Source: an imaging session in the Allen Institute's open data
# Repetition mainly quiets the few strongest inputs to cortical dendrites

When a picture repeats, neurons in visual cortex respond to it less. One might imagine that all their excitatory inputs are turned down a little. The dendrites recorded here did something else. Of 152 synapses, five supplied a third or more of the net response to each of two gratings. When that grating was repeated, those five together lost about 60% of their response in both tests, while the other 147 together lost far less. The strongest synapse of all nearly stopped following the grating within half a minute and needed minutes to recover.

The repeated grating therefore reached the dendrites as a different pattern of input, with most of its dominant voices muted. This is one session in one mouse, and the effect rests on a handful of synapses, but it appeared twice, with two gratings and two separate sets of inputs.

## The dendrites and the experiment

A cortical pyramidal neuron receives thousands of excitatory synapses. Each releases glutamate, with some probability, when the sending neuron fires. A fluorescent glutamate sensor on the receiving dendrite turns release into a local flash, and current sensors can resolve single synapses in living visual cortex (Aggarwal and colleagues, Nature Methods, 2025). The flashes show what a neuron is told. They do not show how much current each synapse delivers, or whether the neuron fires.

This session imaged two fields of dendrites at once, for 66 minutes, in the left visual cortex of an awake, eight-month-old male mouse. The records do not name the sensor, cell type or depth. The signals are small spots along dendrites whose flashes last about 45 ms, so I treat them as glutamate release and call each spot a synapse. Field A held 62 and field B held 90, after probable duplicates were set aside. The branches in field B radiate from a common centre, as basal dendrites do. Whether both fields belong to one neuron is unknown. Field A was mostly lost after minute 43.

The mouse was free to run, and did so about a third of the time. A large drifting grating appeared for about a third of a second every 0.7 seconds. In three mixed blocks, 15 drift directions and a blank were equally likely. Between these came two 18-minute blocks in which one grating filled 94% of the slots, first the 0° grating and then the 90° grating. The remaining slots held rare gratings or omissions. Small patches mapped receptive fields at the end.

A response here is the average rise in fluorescence 100 to 500 ms after a grating starts, as a percentage of baseline brightness. It is measured from the preceding gap or, for tuning, from the blank screen. A strong synapse is one with a large rise. Comparisons between blocks are matched for running, and bracketed ranges are 95% confidence intervals.

## The inputs agree on place and differ on orientation

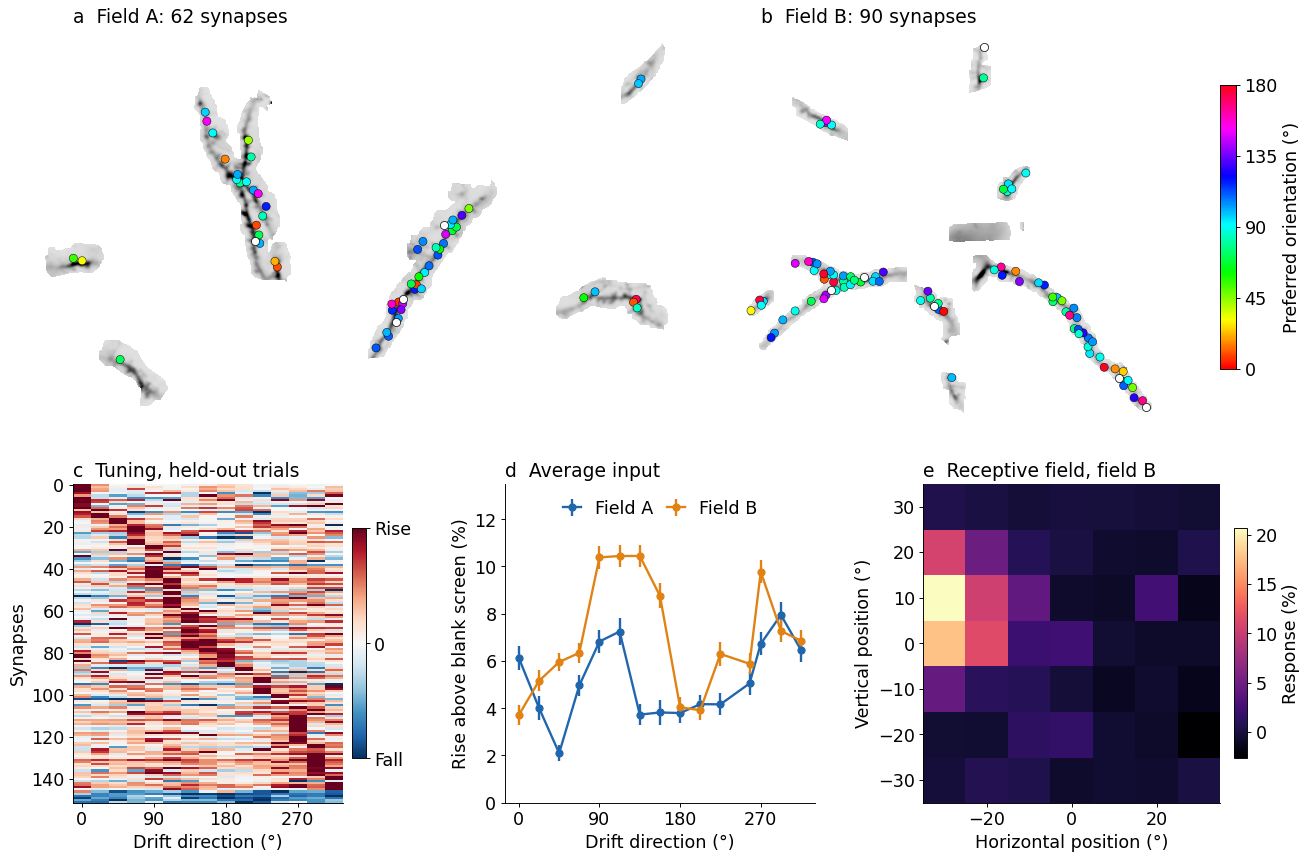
Nearly every synapse, 149 of 152, distinguished among drift directions, and this held after discounting the signal shared across each field. Their sizes were very unequal. The median synapse rose 19% above its blank-screen level for its best grating, 47 rose more than 30%, and four more than doubled in brightness. For any one direction, the five strongest supplied 19% to 41% of the net summed response.

The 47 larger inputs were sharply tuned. Turning the grating by 22.5° halved their response, and turning it by 45° left about a fifth. They were also stable: in field B, their preferred orientation moved by a median of 4° between the first and last mixed blocks.

All orientations were represented, with a bias. Among the tuned, excited synapses, 45% preferred 90°, 112.5° or the opposite directions, where an even spread would give 27%. The average input was about twice as large for the best direction as for the worst (panel d). Preferences were intermingled along branches (panels a and b; white dots are untuned or suppressed synapses). Synapses more than two or three spot widths apart were no more alike than chance, and the likeness of closer ones could come from shared light or glutamate.

Position was far more uniform. In field B, 69 of 90 synapses had a measurable receptive field, and 93% of these peaked within 20° of one point. That point lay at the edge of the mapped area, so the true scatter may be wider (panel e).

The probable explanation is that these dendrites sample many neurons from one part of the visual map, where cells with different orientation preferences live side by side. A grating thus excites a few well-matched inputs strongly and many others weakly.

## Repetition lowers the peak of the input

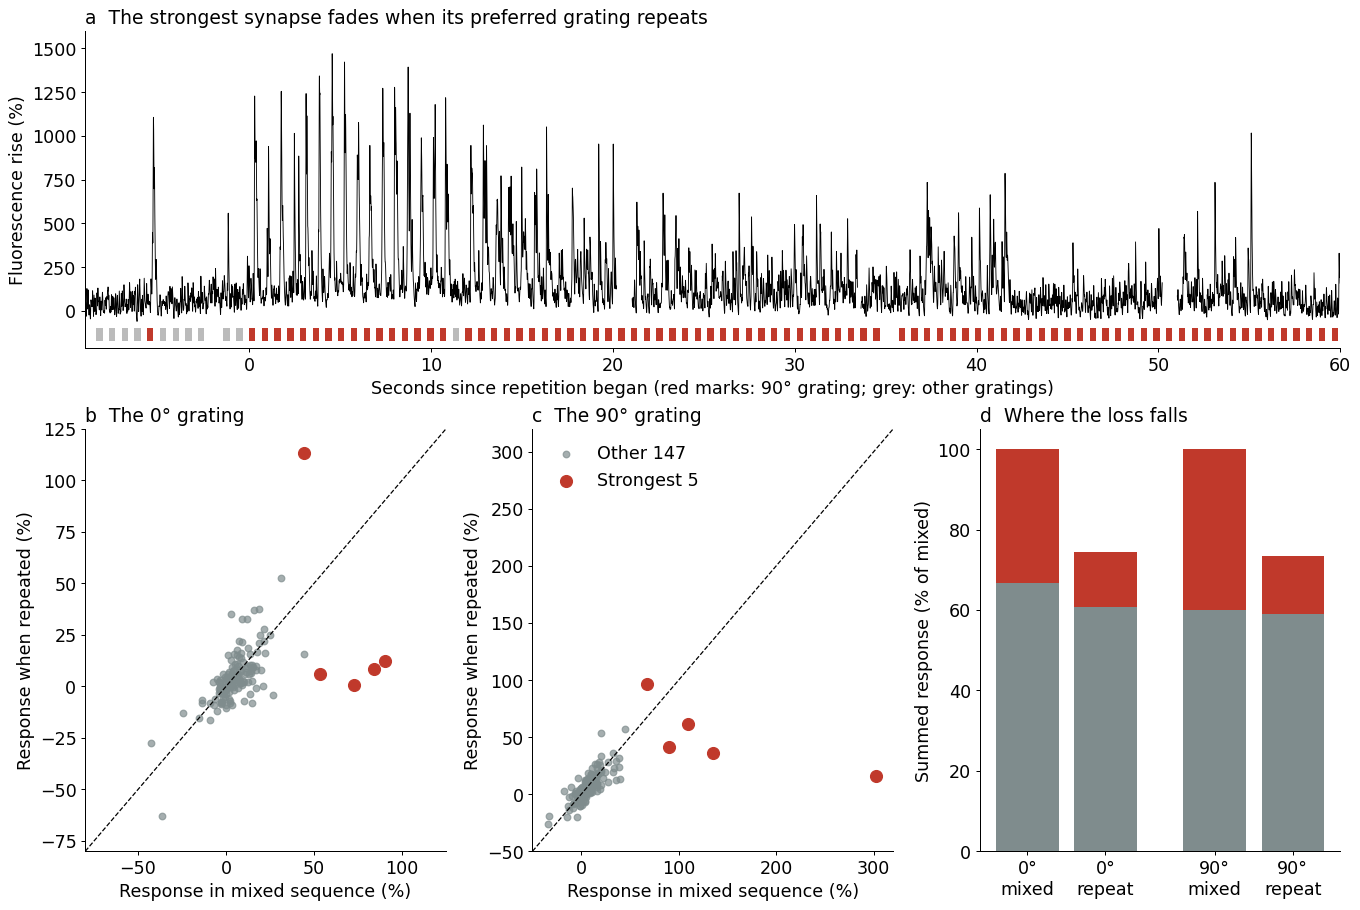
The five strongest inputs for the 0° grating averaged a 69% response in the mixed blocks and 28% when it was repeated. They kept 41% of their response (34 to 48%), while the other 147 together kept 91% (73 to 119%). The top four almost vanished, keeping 9%, but the fifth more than doubled (panel b). It was tied for that place with a synapse that faded, and with that one instead the five kept 12%.

The 90° grating had its own five strongest inputs. They fell from 142% to 51%, keeping 36% (31 to 42%), while the others kept 98% (79 to 120%). Again the top four fell, keeping 24%, and the fifth grew, by about 40% (panel c). One synapse, shown in panel a, dropped from 302% to 17% and made up more than half of that group's loss. The second strongest had done most of its falling before the repetition began.

The result does not depend on counting exactly five: in each test, the ten strongest supplied about half of the response and lost about half of it. The share carried by the leading five shrank from 33% to 18% in the first test, and from 40% to 20% in the second. The sum itself fell by about 27% in each (panel d). That last figure is the least secure: depending on the baseline and comparison block, it ranges from no loss to about half. Measured against each block's empty slots, for example, the weaker synapses kept roughly 80%. Their total also hid gains and losses that cancelled.

Inputs tuned one step away from the repeated orientation lost almost nothing. Yet an exact match did not guarantee a loss. Weaker synapses that preferred the repeated direction kept about 40% of their response in the 0° test but about 90% in the 90° test. Neither matching nor strength alone predicted which inputs would fade.

Several dull explanations fail. The top four were not lucky picks, since independent halves of the mixed trials identified the same four. Each set spanned both fields, which argues against a local loss of focus. The first set kept 11% of its response in stillness and 7% during running; the second kept 26% and 23%. Bleaching fits poorly, because their brightness between gratings changed by less than 10% and their responses came back, though temporary wear on the sensor at the busiest spots cannot be wholly excluded.

In other work, the population response of mouse visual cortex shrinks as a stimulus becomes more probable, while largely keeping its pattern across neurons (Tring, Dipoppa and Ringach, Nature Communications, 2023). Under the extreme repetition used here, the pattern across synapses did change. The likely cause is fatigue of the sending neuron, depletion of its terminal, or adaptation in the circuit that drives it. Glutamate imaging cannot separate these, but all act before the receiving dendrite does anything. My guess is that the neuron's firing would fall by more than its summed input, because a spike threshold magnifies the loss of a peak.

## The loss takes seconds, and recovery can take minutes

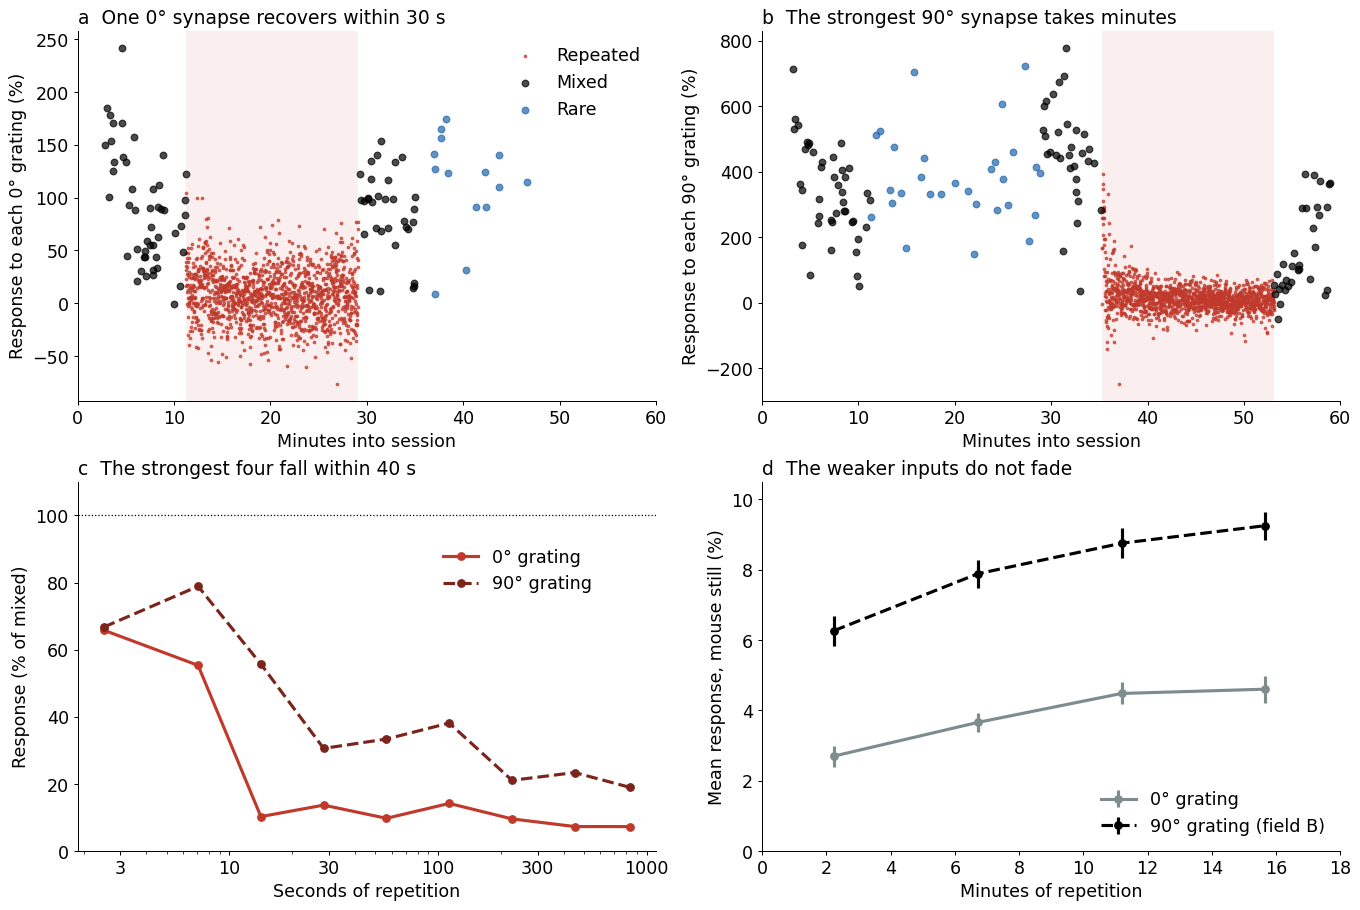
One repeat did little. When a preferred grating happened to come twice running in a mixed block, the larger inputs still gave 90% of their usual response (76 to 102%). Deep adaptation needed a few dozen presentations. The four leading 0° inputs gave 65% of their usual response in the first five seconds and 10% between seconds 10 and 20. The four leading 90° inputs held at 70 to 80% for ten seconds and reached 30% between seconds 20 and 40. Neither group fell much further in the next 17 minutes (panel c). Each onset happened only once, and both times the mouse began running about ten seconds in, so these timings are approximate.

The strongest 90° synapse lost its timing before it fell quiet. Between seconds 20 and 40 it still flashed often, but nearly as much in the gaps as during the gratings. That scattered release faded over the following minutes.

Recovery differed among synapses. The 0° group was back to about three quarters of its usual response within 30 seconds of the mixed sequence resuming. That estimate rests on two presentations, but the next two agreed. Two members recovered at once (one is in panel a), while the strongest took about two minutes. The strongest 90° synapse stayed below 20% of its earlier response for two minutes, reached 55% in the next two, and reached 79% in the two after that (panel b). Its response to the opposite drift direction, never shown during the repetition, was also low: 56%, against 111% and 172% in the earlier mixed blocks.

Two processes would account for this. One builds and clears within tens of seconds. A slower one may appear in inputs that have been driven exceptionally hard, perhaps through exhaustion of their reserve of vesicles. That second process is a guess based mainly on one synapse.

The weaker inputs showed no progressive fading. With the mouse still, their average response went from 2.7% to 4.6% between the first and last quarters of the 0° block. In field B it went from 6.3% to 9.3% across the 90° block (panel d). This could be slow compensation, but the trend was statistically marginal and partly reflected quieter gaps between gratings. In the first block it vanished when the mouse had been still for over 15 seconds, so arousal may explain it.

## A rare grating can evoke more input, but not reliably

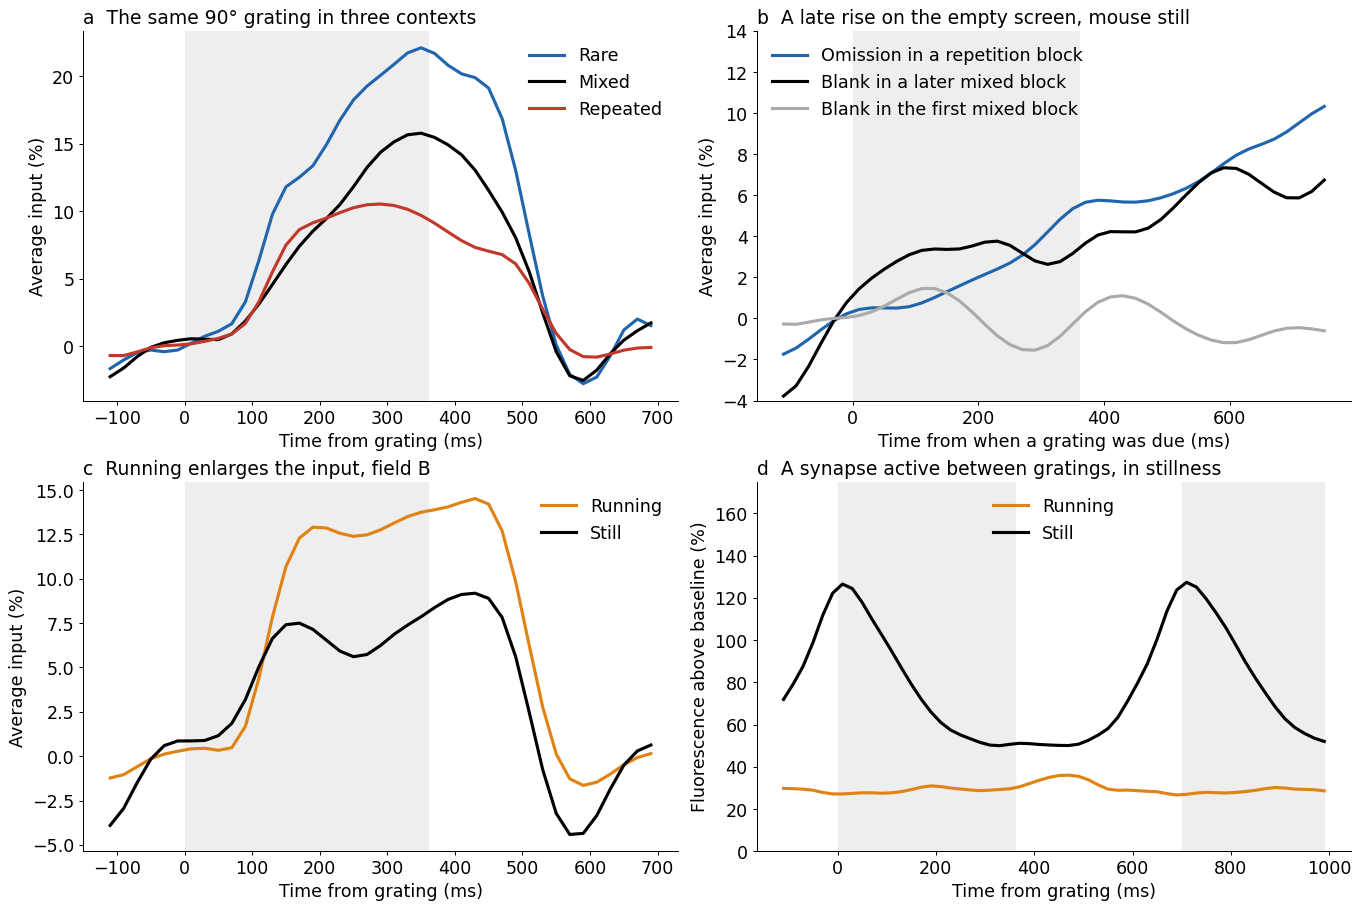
If the cortex flags surprise, a rare grating should evoke more input than the same grating in a mixed sequence. The 90° grating did. Among repeated 0° gratings it evoked 1.55 times its response in the neighbouring mixed blocks (1.23 to 1.88; panel a, with the grating period shaded). The usual synapses still led: the two patterns correlated at 0.95, or 0.73 without the five strongest. The extra input was spread broadly, however. The five strongest grew 1.3-fold and the rest 1.7-fold, and the half of the synapses that normally gave no net response supplied about a quarter of the excess.

The other three tests were inconclusive. A rare 45° grating among 0° gratings gave a ratio of 1.29 (0.92 to 1.73). Among 90° gratings, the rare 0° gave 1.19 (0.54 to 1.66) and the rare 45° gave 0.79 (0.40 to 1.50). These last two had less data from field A.

Electrical recordings in mice place deviance signals in the upper cortical layers, later than the first sensory response (Gallimore, Ricci and Hamm, preprint, 2023). Here the excess was already present in the first 100 ms of the response, 11% against 6%. Such an early gain suggests that the inputs were simply better rested, since a mixed block contains many similar orientations and the 0° block contained almost none. However, long pauses between similar gratings in the mixed blocks raised responses by about 15% at most. Rest on that timescale cannot explain the whole effect, and a true context signal remains possible.

## Input creeps upward when the screen stays empty

When an expected grating failed to appear, the synapses did not supply the missing response on schedule. In the usual response window, input rose 2.7% after omissions and 1.6% after blanks in the mixed blocks, an unreliable difference.

Instead, input in both fields climbed slowly through the pause (panel b). With the mouse still, it stood 8% above the preceding gap between 500 and 760 ms after the grating was due. That is as large as the average response to a real grating. Ordinary blanks in the two later mixed blocks gave a similar rise, 6%. During running, both rises were only 2 to 3%. Omissions exceeded these later blanks by 3 percentage points in field A (−1 to 7) and by almost nothing in field B, so neither field clearly signalled that one particular grating was missing.

Unexpectedly, blanks in the first mixed block produced no rise in either field. It emerged only later in the session, whether through experience of the sequence or a change in the animal's state.

Visual cortical neurons in another study ramped steadily through omissions, with no distinct response at the expected moment (Nitzan and Buzsáki, Science Advances, 2025). The slow rise here resembles that more than a timed error signal. It may be a recovery from the suppression left by each grating, or feedback arriving from another area.

## Running enlarges the input before the dendrite receives it

Running raised the average grating response 1.6-fold. Field B went from 7.2% to 12.7%, with a boost in all three mixed blocks (panel c). Field A went only from 5.5% to 7.1%. Responses shifted reliably upward at 48 synapses and downward at about seven.

In field B, average brightness between gratings differed by about one percentage point between the two states. The effect was thus tied to the stimulus, which tissue movement would not easily produce. In field A the level between gratings also rose, by about four points after allowing for bleaching, and movement is harder to exclude there.

Running is known to increase visual responses in mouse cortex and to weaken the suppression caused by large stimuli (Ayaz and colleagues, Current Biology, 2013). These synapses show that part of such a gain is already present in the glutamate a neuron receives, probably because the sending cells fire more. Without a pupil measurement, running cannot be separated from the arousal that accompanies it.

## Some inputs prefer the empty screen

Six synapses, 4% of the total, released less during gratings than during blanks. Five were suppressed by all 15 directions. One of them built up its activity in the gaps between gratings, peaking as the next grating began, and only while the mouse was still (panel d). Its gap signal averaged 112% above baseline in stillness and 30% during running, when it was flat. The sending cells may be tonically active neurons inhibited by contrast, though their location is unknown. Through them, a dendrite receives excitation that reports the absence of a pattern.

Only three synapses had no detectable grating response of either sign. This probably understates the nonvisual input, because a synapse had to be active to be found at all.

During 173 brief blank periods, well-separated synapses fluctuated almost independently, with an average correlation of 0.02. One pair stood out at 0.7 and may be two contacts from a single axon. Pairs with similar tuning were scarcely more coupled than pairs with dissimilar tuning, 0.021 against 0.019. Their coupling on the blank screen only weakly resembled their shared trial-to-trial variation during gratings (correlation 0.17). These inputs therefore showed little sign of replaying grating patterns when nothing was shown. Pauses of a second are not true rest, and both measurement noise and chancy release lower such correlations, so the sending neurons may be more coordinated than their synapses appear. At the dendrite, though, most inputs fluctuated largely on their own, just as one could fade under repetition while its neighbours carried on.

